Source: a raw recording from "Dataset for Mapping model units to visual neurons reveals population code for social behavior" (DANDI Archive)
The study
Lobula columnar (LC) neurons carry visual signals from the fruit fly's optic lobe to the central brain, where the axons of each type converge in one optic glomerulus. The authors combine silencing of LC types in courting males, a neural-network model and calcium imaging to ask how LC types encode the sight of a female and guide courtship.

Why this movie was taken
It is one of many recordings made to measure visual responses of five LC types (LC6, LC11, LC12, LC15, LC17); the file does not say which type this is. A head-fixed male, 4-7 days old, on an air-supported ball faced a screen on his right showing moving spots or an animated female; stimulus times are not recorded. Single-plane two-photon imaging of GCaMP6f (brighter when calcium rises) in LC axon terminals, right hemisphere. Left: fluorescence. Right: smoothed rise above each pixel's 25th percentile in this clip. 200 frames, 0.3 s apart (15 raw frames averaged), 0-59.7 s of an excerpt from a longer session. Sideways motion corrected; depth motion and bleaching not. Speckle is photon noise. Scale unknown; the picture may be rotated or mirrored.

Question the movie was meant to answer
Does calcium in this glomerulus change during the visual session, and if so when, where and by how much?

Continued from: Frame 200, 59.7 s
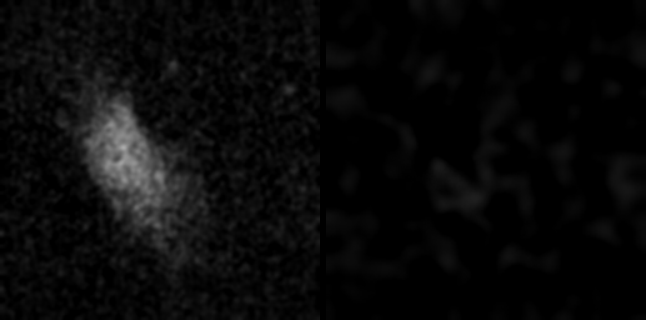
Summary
LC neurons detect visual features with dendrites in the lobula and send axons to one optic glomerulus, where most types largely lose their retinal map (PMC5293491). Firing opens calcium channels in the terminals; this calcium drives transmitter release and brightens GCaMP6f, which dims as calcium is cleared.

Here the terminals stayed near resting calcium for most of the minute. Four brief signals interrupted this: about 12.0 s, mostly gone by 12.6 s; 17.7–18.6 s, peaking at 18.0 s; 32.4–33.3 s, peaking at 32.7 s; and 36.0–36.6 s, peaking at 36.3 s. Each rose within 0.3–0.6 s, spread over both lobes and fell over about 0.6–0.9 s, as short bursts of firing followed by calcium clearance would. Responses of several hundred milliseconds are typical of these neurons (PMC9651947). Almost no part of the neuropil dimmed during the signals, whereas a depth shift in another recording of this set dims one part while brightening another. Calcium is therefore the likeliest main source, with some brain movement likely near 36 s. Weaker rises of 8–10% occurred at 22.8, 42.9 and 48.6 s. No strong signal was seen after 37.2 s, although the neuropil stayed about as bright.

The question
Yes: terminal GCaMP6f signal changes near 12, 18, 33 and 36 s, each time for about 0.5–1.5 s. Averaged over the glomerulus, the peaks are about 25%, 80%, 26% and 42% above rest; the second and fourth are lower bounds because the brightest foci exceed the display range. The brightest foci lie in the denser lobe, but relative to its own baseline the tapering lobe rises about as much. Frames at 17.7, 18.0 and 36.3 s show the strongest rises; 0.0, 26.7 and 59.7 s show near rest.

These are relative fluorescence changes, not calcium concentrations, and without a calcium-independent marker a contribution from depth movement cannot be fully excluded. A slow rise confined to the tapering lobe at 55.5–59.4 s, with part of the denser lobe dimming, looks more like such movement. Without stimulus times, no signal can be assigned to a spot or female image.

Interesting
1. The denser lobe shows nearly the same strand and marginal spot at 17.7 and 36.0 s, and the strand again, weakly, at 48.6 s, whereas the signals near 12 and 33 s light up different sites. The same axons may be recruited repeatedly, and others by other stimuli. I am confident of the resemblance but less sure of its cause, since the imaged depth may also differ. Volumetric imaging with a calcium-independent red marker could decide.

2. Near 36 s faint structures outside the glomerulus shift or fade, so the brain probably moved as the terminals brightened. The fly's own movement might shift the brain and also change LC activity, but walking weakens responses in LC11, LC12 and LC15 and not detectably in LC6 or LC17 (PMC9651947). A behavioural link is a guess. Ball tracking, trials in darkness and flies expressing GFP instead of GCaMP would test it.

3. The two lobes rise in similar proportion in most signals, as expected if intermingled axons share a drive, but at the 32.4 s onset the tapering lobe gains more (about 26% against 15%). Subsets of axons might differ in timing, or boutons in calcium entry. Confidence is low, because this rests on one or two samples. Sparse single-axon labelling, with objects shown at known positions and motion tracked, could test for residual maps or local inhibition.

